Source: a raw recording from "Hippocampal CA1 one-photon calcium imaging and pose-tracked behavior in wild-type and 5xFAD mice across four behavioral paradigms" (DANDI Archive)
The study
A resource of miniscope recordings from 47 mice in open-field and contextual fear tasks, made for asking how CA1 cells represent place, movement, objects and context across days, genotypes and treatments (saline or MK-801).

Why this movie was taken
It is one recording of many, not chosen for what it shows. Wild-type male F37, 13 months, freely explores a round 98 cm arena on day 1 of 3; no injection that day. Dorsal CA1 is imaged through a GRIN lens; GCaMP6s brightens as calcium rises in active neurons. Left: fluorescence, fixed contrast. Right: local dF/F above each pixel's 30th percentile, diffuse background subtracted, black 0 to white +52.4%; field-wide changes show only on the left. The clip lasts 59.43 s (178 frames, each averaging 10, about 0.34 s apart), starting 406 s into the session; 2.53 µm per pixel. Motion-corrected by the authors; lossy compression leaves blocky texture. Behaviour is not visible; scoring: by the wall 6.8-17.8 and 19.3-45.3 s; middle zone 0-6.8, 17.8-19.0 and 45.3-59.4 s; 2 s mean speeds 2-15 cm/s before 26 s, 1-5 cm/s after.

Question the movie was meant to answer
Which CA1 cells change calcium during free exploration, when, and does this relate to position or speed?

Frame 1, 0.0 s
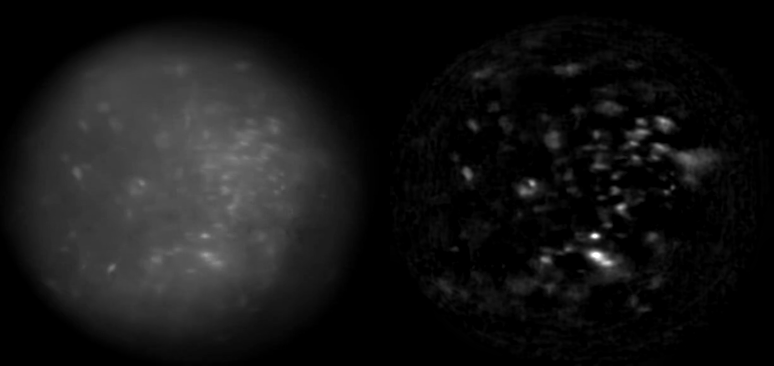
Dorsal CA1 is a thin sheet of densely packed pyramidal cells. They receive input from CA3 and entorhinal cortex, and local interneurons hold most of them quiet at any moment. In other work, many of these cells fire in bursts when the animal crosses a particular place, with running speed and theta rhythm shaping how strongly. Spikes open voltage-gated calcium channels, and GCaMP6s reports the calcium that enters. Because calcium and sensor signal outlast the spikes by seconds after a burst, a bright soma reflects recent firing rather than single spikes. The CAG promoter is not neuron-specific (PMC8426581), so interneurons and some astrocytes may also carry the sensor. The recording asks which cells join in as this mouse moves between the wall and the middle of the arena, then slows.

The mouse starts in the middle zone, and a sparse subset of the population already holds calcium above its own baseline. A close pair of somata and a compact neighbour are the strongest in dF/F, while dozens of cells in the dense cluster nearby are only modestly raised. Many spots in the raw fluorescence are dim or absent in dF/F, so resting brightness alone does not mean activity. The broad hazy patches are probably out-of-focus cells or neuropil. One frame cannot show whether these transients are rising or decaying, nor tie any cell to place.

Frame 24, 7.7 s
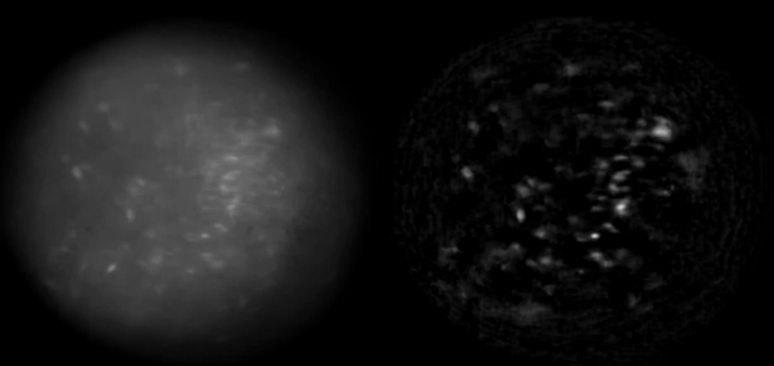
Activity passes from one small group of CA1 cells to another while the mouse is moving, mostly within the middle zone. The close pair that led at the start fades steadily, to about half by 5 s, so its main burst was probably ending as the clip began. Its compact neighbour brightens again near 2.7 s, then declines smoothly and still keeps about 70% of that peak at 6.4 s. So slow a fade suggests continued spiking.

Meanwhile a soma in the dense cluster peaks near 2.7 s, and several neighbours remain raised to 5 s. A group at the cluster's far edge brightens by 4.0 s and then slowly declines. Another cluster soma brightens afresh from about 6 s and is the strongest source at 7.7 s. An isolated oval soma, quiet at 5.0 s, rises from about 5.5 s and is bright by 6.4 s, before the mouse enters the wall zone at 6.8 s, so contact with that zone cannot have triggered it.

Staggered onsets fit selective excitation of cells against background inhibition, as when place cells fire in sequence, but one pass cannot separate place from speed or heading. Overlapping out-of-focus light may make the crowded cells look more synchronous than they are.

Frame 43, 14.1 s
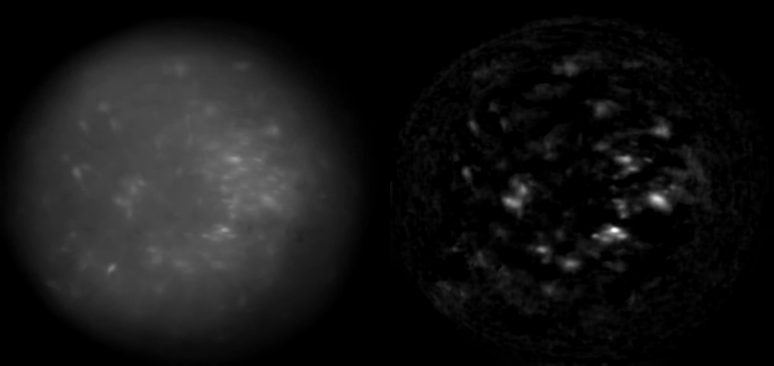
CA1 keeps changing which cells are active, although the mouse stays by the wall throughout. Being in the wall zone therefore cannot by itself explain who fires. Different positions along the wall, heading or changing speed could, and place-selective firing is only one candidate.

At the lower edge of the dense cluster, a soma that was already modestly active roughly doubles its signal by 10.7 s and keeps rising to 14.1 s, so it is probably spiking repeatedly. The compact neighbour that was bright early in the clip goes on fading smoothly, with no step as the other rises, so the two overlap rather than switch. On the cluster's outer flank, a faint haze at 10.7 s becomes a compact, strong source by 14.1 s, also brighter in raw fluorescence. This may be one cell increasing its firing, or a soma joining out-of-focus activity.

Outside the cluster, the oval soma fades by about 9.7 s while an adjacent group rises and strengthens towards 14.1 s. The cluster's far-edge group continues its slow decline. Such different time courses in neighbours suggest that adjacent cells receive different effective drive, though blurred light leaves cell boundaries uncertain.

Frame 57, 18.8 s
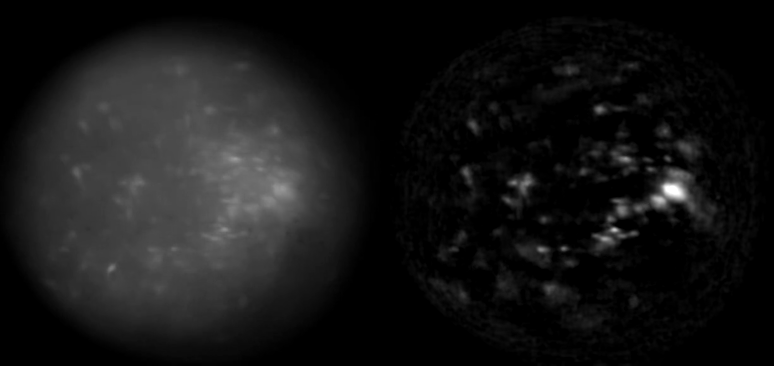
Activity on the dense cluster's outer flank passes to a neighbouring source, which becomes the strongest seen so far. The flank source that was bright at 14.1 s stays active throughout and is only slightly weaker at 18.8 s. The one beside it rises from about 14.4 s, matches it around 17-18 s and dominates at 18.8 s, when it is also clearly brighter in raw fluorescence. A rise lasting several seconds is slow for one brief burst of spikes, so calcium is probably adding up across repeated bursts. By about 17.8 s the source stops gaining on its surroundings, yet both brighten together to 18.8 s. Scattered light contributes to this glow, but the surrounding tissue may also be joining.

The rise began by the wall, before the mouse entered the middle zone at 17.8 s, so that crossing did not start it. It began as the mouse almost paused, at about 2 cm/s, and continued as it resumed at 12-13 cm/s, so it does not simply follow speed. Approach to a place field or heading could still supply the drive.

Elsewhere, small flank somata join from about 14.4 s, peak near 15.8 s and later fade, while the lower-edge soma slowly declines. Recruitment therefore remains local and selective.

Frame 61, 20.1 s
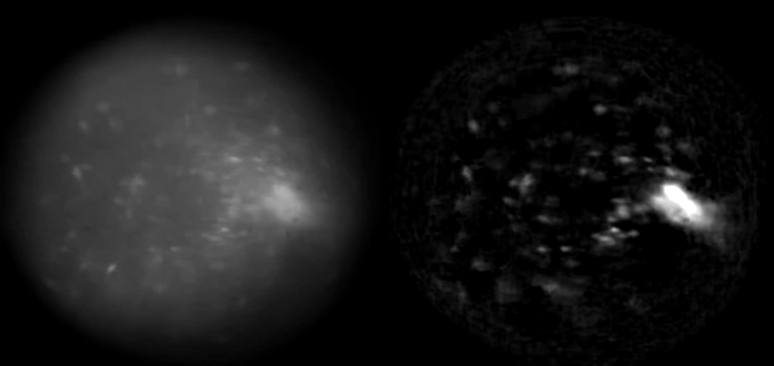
Activity on the dense cluster's outer flank is now spreading rather than passing from one cell to the next. The leading source stays intense, and from 19.1 s a faint strip on its outward side strengthens, fastest between 19.8 and 20.1 s, until the two merge into an elongated patch. The saturated core alone is now roughly 100 µm long, several soma widths. Raw fluorescence brightens in the same direction, so this is a real local rise.

Growth this one-sided is more than scattered light from one cell would give. It suggests that additional cells, or dendrites and neuropil, are taking on calcium. Adjacent cells could be firing together, but an advancing edge also raises the possibility of a local calcium wave, which other work has described in GCaMP-expressing hippocampus (PMC11265795). Too few frames yet separate these.

The strip was already brightening before the mouse returned to the wall zone at 19.3 s, so that return did not start it. Most other active somata hold or dim slightly, so the event is still local.

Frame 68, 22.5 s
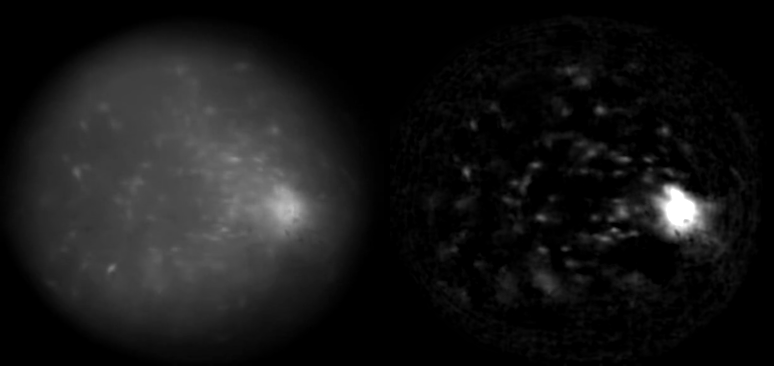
The local calcium rise on the dense cluster's outer flank is now broadening sideways, while the source that lit first has already begun to decline. Between 20.1 and 21.5 s the tissue beside the elongated patch fills in, about doubling the saturated core's width to roughly 70 µm, while the faint outward tail recedes. From 21.5 s expansion stops and the core shrinks slightly. Raw fluorescence stays high across the patch, but at its earliest-lit end it peaks near 20.8 s and falls from then on. Small dark specks keep their place as light grows around them, so they are probably unlabelled structures or vessels silhouetted against diffuse, partly out-of-focus signal.

A continuous patch many somata wide, lit for seconds, favours recruitment of dendrites, neuropil and neighbouring cells over one place cell. Its shifting territory strengthens the local-wave idea, though summed firing in a group could look similar, and dF/F saturation hides the peak.

Elsewhere, the lower-edge somata dim, and a faint curved band beyond the cluster's other side becomes clearer from 20.8 s. The mouse stays by the wall throughout, so no zone crossing explains this growth.

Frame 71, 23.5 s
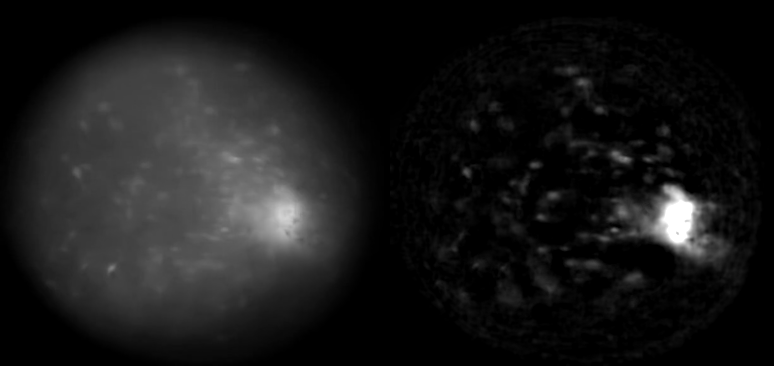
The local calcium rise is now travelling through CA1 tissue along the dense cluster's outer flank. Little moves before 22.8 s. By 23.5 s the earliest-lit end has dropped out of saturation, its edge retreating by roughly 30 µm, while the opposite end has advanced roughly 40 µm and a diffuse skirt beyond it has strengthened. Raw fluorescence brightens the same way, and the dark specks hold their places, so the signal moved rather than the brain.

Calcium decaying behind while rising ahead fits a local wave better than summed firing in a fixed group. In other work, CA1 place cells show no topographic map of space (PMC12933062), so a place sequence would not readily produce this orderly advance. Neighbours probably recruit one another, by a mechanism these frames cannot identify.

Other somata change only modestly, so the event remains confined, and the mouse stays by the wall.

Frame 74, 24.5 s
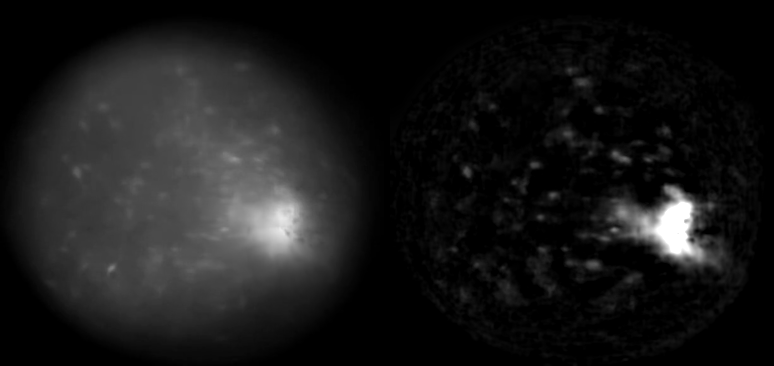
The calcium wave is advancing on two fronts, farther along the outer flank and now also inward, into the dense cluster. Between 23.5 and 24.5 s, the leading end of the saturated core gains roughly 30 µm and the cluster-facing side roughly 20 µm. The tissue between that side and the cluster's somata brightens steadily, in raw fluorescence too. The outward margin, by contrast, gains no ground, so a uniform halo of scattered light would not explain this shape.

Tens of micrometres per second is far slower than ordinary synaptic spread. It is close to the 5-25 µm/s of the confined calcium microwaves described in hippocampus expressing viral GCaMP (PMC11265795), and slower than most spreading depolarization, at 2-9 mm/min in cortex (PMC5602748), though a limited form remains possible. Slow spread could involve glutamate, extracellular potassium or glia, but none is measured here.

The earliest-lit end goes on fading slowly in raw fluorescence while the lit area as a whole grows, so the wave recruits new tissue faster than it releases old. The mouse stays by the wall, and somata elsewhere hold or dim.

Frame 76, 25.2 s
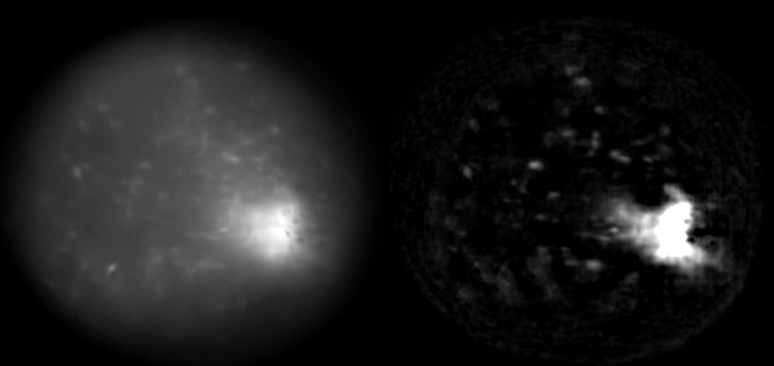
The calcium wave keeps growing, but now mostly by filling in its leading end. Between 24.5 and 25.2 s, that tapered end becomes blunt: its saturated core widens from about 35 to 85 µm, mainly by 24.8 s, while its tip gains only about 10 µm. The haze toward the dense cluster also strengthens. Raw fluorescence rises in both places, and the outward margin barely moves. Much of this is already-raised tissue crossing the display ceiling, so edge speed may overstate how fast the wave travels.

A small soma inside the inward haze stays distinct without brightening much itself. That suggests the spreading signal lies largely in dendrites, neuropil or out-of-focus cells, though somata may join too.

Farther into the field, an isolated soma brightens steadily and a small group becomes clearer, so selective firing continues outside the wave. The curved band fades, possibly from background subtraction beside so bright a source. The mouse remains by the wall.

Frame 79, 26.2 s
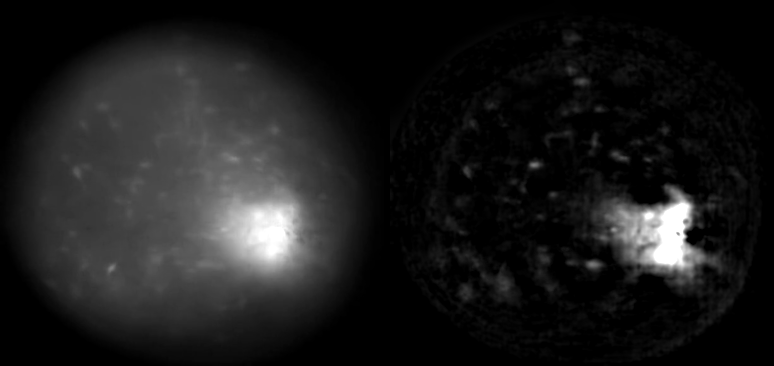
The calcium wave is now invading tissue on its inward side, toward the dense cluster, while its original territory loses relative strength. Between 25.2 and 26.2 s, the inward haze fills in by tens of micrometres, especially beside the leading end, and raw fluorescence widens the same way. The saturated core narrows, its outward margin at the leading end retreating by roughly 25 µm. Because raw signal there stays high, background subtraction may account for some of that retreat.

Inside the haze, a compact, roughly soma-sized source stands out and saturates by 25.5-25.9 s. This supports at least one cell joining the surrounding dendritic or neuropil signal, whereas the small soma deeper in the haze remains modest. Recruitment is therefore uneven.

Outside the wave, several somata dim slightly, without general silencing. The mouse stays by the wall and has been slowing since about 20 s, from 12-13 cm/s through 5-8 cm/s to about 2 cm/s from 26 s. The wave was already spreading by 19-20 s, so this slowing did not start it; whether the wave influences behaviour is untested.

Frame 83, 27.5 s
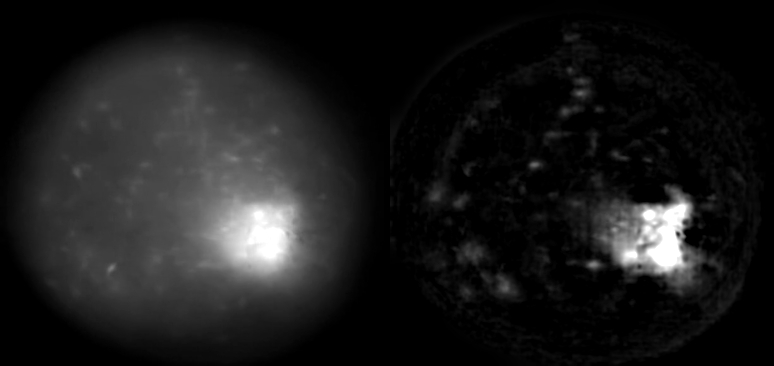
The calcium wave is still pushing inward beside its leading end, and now recruits tissue cell by cell within the haze. Between 26.2 and 27.5 s the inward edge there gains roughly 35-45 µm in dF/F and brightens strongly in raw fluorescence, while beside the earlier-lit part it holds or draws back. The haze behind breaks into compact, roughly soma-sized sources. The one that saturated first grows, several patches between it and the core brighten, and another, about 90 µm inward of the core's centre at the leading end, emerges from 26.9 s and saturates by about 27.2-27.5 s. Raw fluorescence becomes lumpier too, so background subtraction alone does not create this.

Somata therefore appear to contribute substantially, alongside dendrites and neuropil. Probably a diffuse rise comes first, and individual cells then cross into strong calcium entry at different times. The earliest-lit end goes on losing calcium.

Far from the wave, raw fluorescence begins to fall across the field, by about 5% by 27.5 s, just after the mouse has slowed. A few small sources still strengthen, so selective activity continues as the mouse moves slowly by the wall.

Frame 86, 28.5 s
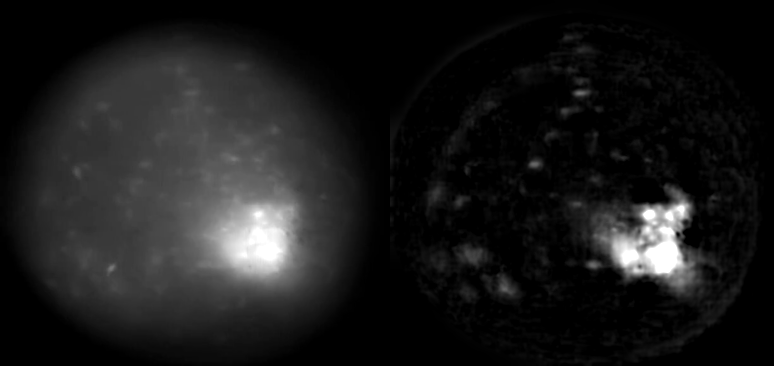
The calcium wave's recovery now becomes obvious at its earliest-lit end, while its leading end stays strongly active. From 27.9 s, the continuous saturated core splits there and breaks into compact, roughly soma-sized sources. Raw fluorescence at that end has been falling since about 21 s and keeps falling, so this is a real decline in calcium rather than only background subtraction. Diffuse neuropil or out-of-focus signal may be clearing first, leaving individual somata still loaded with calcium.

At the leading end, the core remains saturated and rounds up to about 80 µm across. The inward source that saturated by 27.5 s keeps growing, to about 40 µm wide, and its surrounding haze brightens. That is larger than one pyramidal soma, so it probably contains several cells or one cell with neighbouring neuropil. The wave's weight is therefore shifting along its path and inward.

Elsewhere, individual sources hold or flicker, but raw fluorescence far from the wave is sinking steadily across the field, with no front crossing it. Lower activity in the nearly still mouse, depression after the wave, altered blood flow or a slight focus shift could each cause this.

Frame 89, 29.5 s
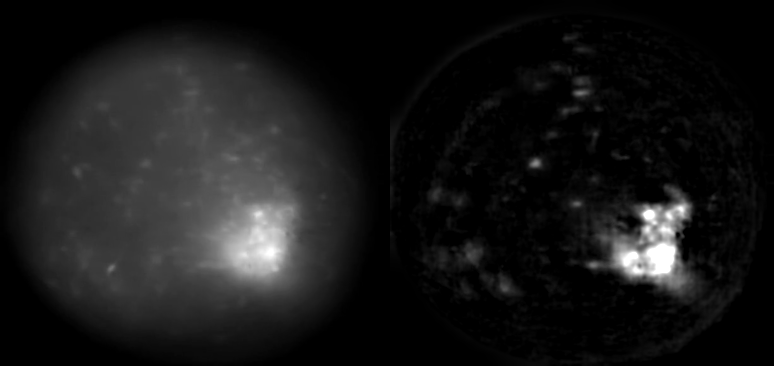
The calcium wave gains no ground over this second, and recovery has now reached its leading end. Raw fluorescence there falls from 28.5 to 29.5 s, and its broad bright centre breaks into smaller peaks. The dF/F core stays saturated, so it hides this decline. The haze toward the dense cluster thins too, and the inward source, still large at 28.9 s, loses about half its saturated area by 29.5 s.

Calcium entry has probably dropped below the rate at which pumps and exchangers remove it, with GCaMP6s unbinding smoothing the fall. The diffuse signal again fades before compact sources, supporting my suggestion that neuropil or out-of-focus light clears first while some somata stay loaded. Several small sources between the core and the earlier-lit end stand out more in dF/F, but falling background could produce that without new firing.

Far from the wave, raw fluorescence has now lost about 12% since 26 s, although the isolated soma still brightens slightly and holds. The whole field is dimming rather than one group of cells falling silent. The mouse remains by the wall, moving slowly, so no zone change explains the recovery.

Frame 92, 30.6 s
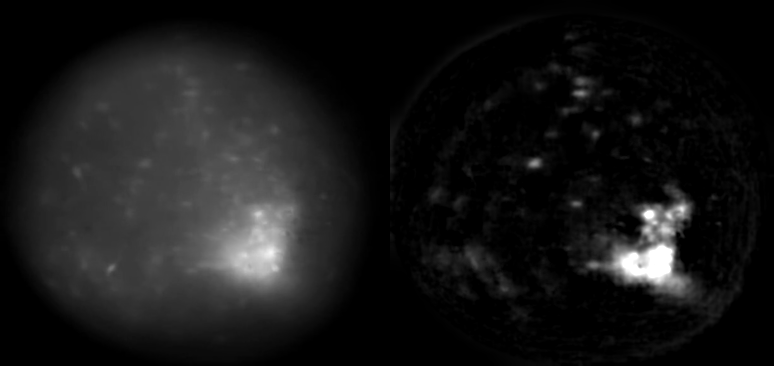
The calcium wave is recovering unevenly, and its leading end regains some ground on the inward side. After little change to 29.9 s, the inward source there widens by 30.2 s and joins the saturated core, leaving only a small dark gap, and it stays joined at 30.6 s. The haze around it also strengthens. Raw fluorescence rises slightly from 29.5 to 30.2 s along that end's far margin, so the regrowth is real, although background subtraction may exaggerate the merger. The raw peak nonetheless keeps falling, so this looks like local recruitment or renewed firing within a declining event, not a second wave.

Toward the earliest-lit end, the small sources in the connecting neck fade, while one compact source stays saturated. Cells there are probably clearing calcium at different rates, or a few are still spiking.

Across the field, two small sources become more distinct by 30.2 s and persist, while patches near the opposite edge dim. Selective activity therefore continues outside the wave as the mouse moves slowly by the wall.

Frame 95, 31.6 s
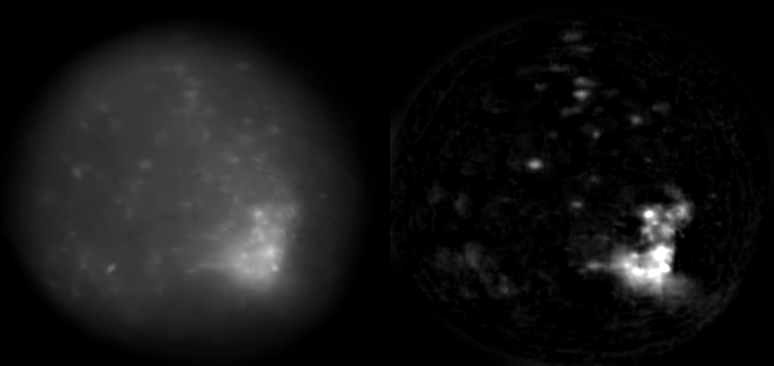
The calcium wave is now recovering across its leading end, and the inward regrowth seen at 30.6 s has already reversed. Raw fluorescence dims there. From 30.9 s the merged inward source loses its saturated centre and resolves into several compact points, and by 31.2 s the main core is also splitting into roughly soma-sized peaks. This repeats the sequence at the earliest-lit end about three seconds earlier, so recovery follows the path of the wave. It strengthens the idea that diffuse neuropil or out-of-focus signal clears before some somata, which are probably still firing or extruding calcium slowly.

Faint haze lingers along the core's outward margin at 31.6 s, but without a clear raw rise. Relaxing background subtraction could explain it, so I do not read it as a new front.

The compact source in the earlier-lit part shrinks only slightly. Elsewhere, the isolated soma and small distant groups largely hold. Raw fluorescence far from the wave is about 15% below its level at 26 s, however, so the field as a whole has dimmed. Sharp, steady spots dim even more than the diffuse glow, which makes a small focus change one explanation besides reduced activity or altered blood flow.

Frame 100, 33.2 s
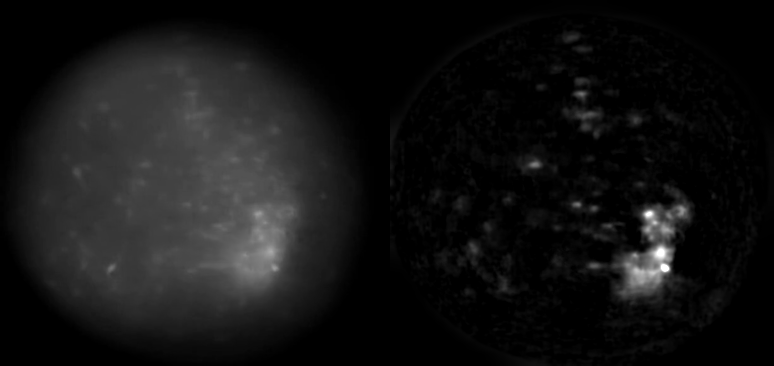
The calcium wave is collapsing at its leading end, leaving a few calcium-loaded cells in a fading haze. From 31.6 to 33.2 s, raw fluorescence there falls steadily, and the saturated dF/F core shrinks to two compact, roughly soma-sized sources. The lower one stays saturated and stands out in raw fluorescence as the glow around it clears, so that cell is probably still firing or slow to extrude calcium. The faint outward haze also fades, supporting my view that it was not a new front. The earliest-lit end changes little, so recovery there is now slower than at the leading end.

Selective activity becomes more visible outside the wave. A faint partner appears beside a small soma by 32.9 s, and a distant group strengthens in both dF/F and raw fluorescence, suggesting real firing. Weak sources also emerge in the dense cluster from 32.6 s, though relaxing background subtraction could reveal them. The isolated soma dims slightly while the mouse remains slow by the wall.

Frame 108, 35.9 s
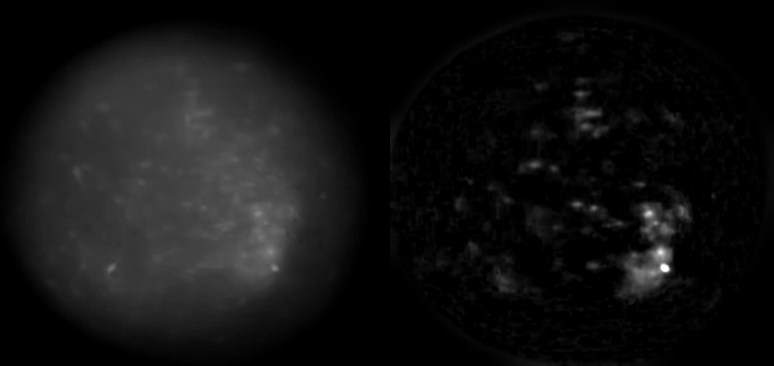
The calcium wave keeps recovering without any new front, and the last strongly loaded cells now separate from one another. From 33.2 to 35.9 s, raw fluorescence and dF/F haze fall gradually at the leading end. The upper of its two compact sources loses most of its saturation from about 34.2 s, while the lower one stays saturated at nearly constant size. That cell outlasts the clearing around it by seconds, so it is probably still firing, although impaired calcium extrusion would look similar. The earliest-lit end, almost steady before, now dims slowly too. The haze at the leading end halves about every 3 s, close to the 3-4 s fade of the isolated oval soma's transient near the start. Ordinary clearance and sensor decay could therefore account for it without continued calcium entry.

Beyond the wave, the isolated soma weakens to about 34.6 s, and a small neighbour appears beside it by 35.6 s and strengthens slightly. A source just inward of the earliest-lit end brightens by 34.2 s, then fades, while a nearby pair holds. Selective activity thus continues as the mouse moves slowly by the wall.

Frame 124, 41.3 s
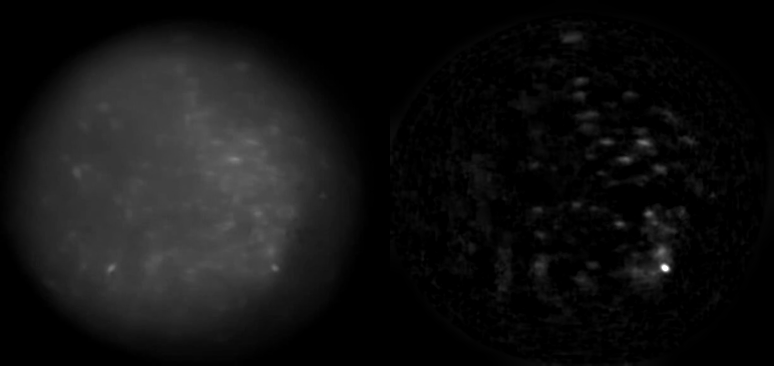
CA1 activity is moving away from the fading wave, as separate cells in a part of the dense cluster beyond the wave's territory become active. Faint sources appear there from about 37.6 s. By 40.3-41.3 s several distinct somata stand out, one of them clearly brighter in raw fluorescence, so relaxing background subtraction cannot explain them all. They light up as scattered points rather than a continuous front, which fits selective firing better than the wave arriving. A broader raw glow around them probably includes neuropil and out-of-focus cells.

The wave's haze keeps clearing at both ends, and the upper compact source fades into it. The lower cell stays near saturation in dF/F, but its raw contrast peaks near 37 s and is about 15% lower by 40.3 s. Its calcium has therefore begun to fall, though slowly enough that sustained firing or slow calcium extrusion both remain possible.

Just inward of the wave, one source peaks near 36.9-37.6 s and then declines slowly. A diffuse patch farther inward brightens at 36.9 s, shrinks to a compact spot, then weakens. The mouse remains slow by the wall, so zone alone cannot explain these handovers.

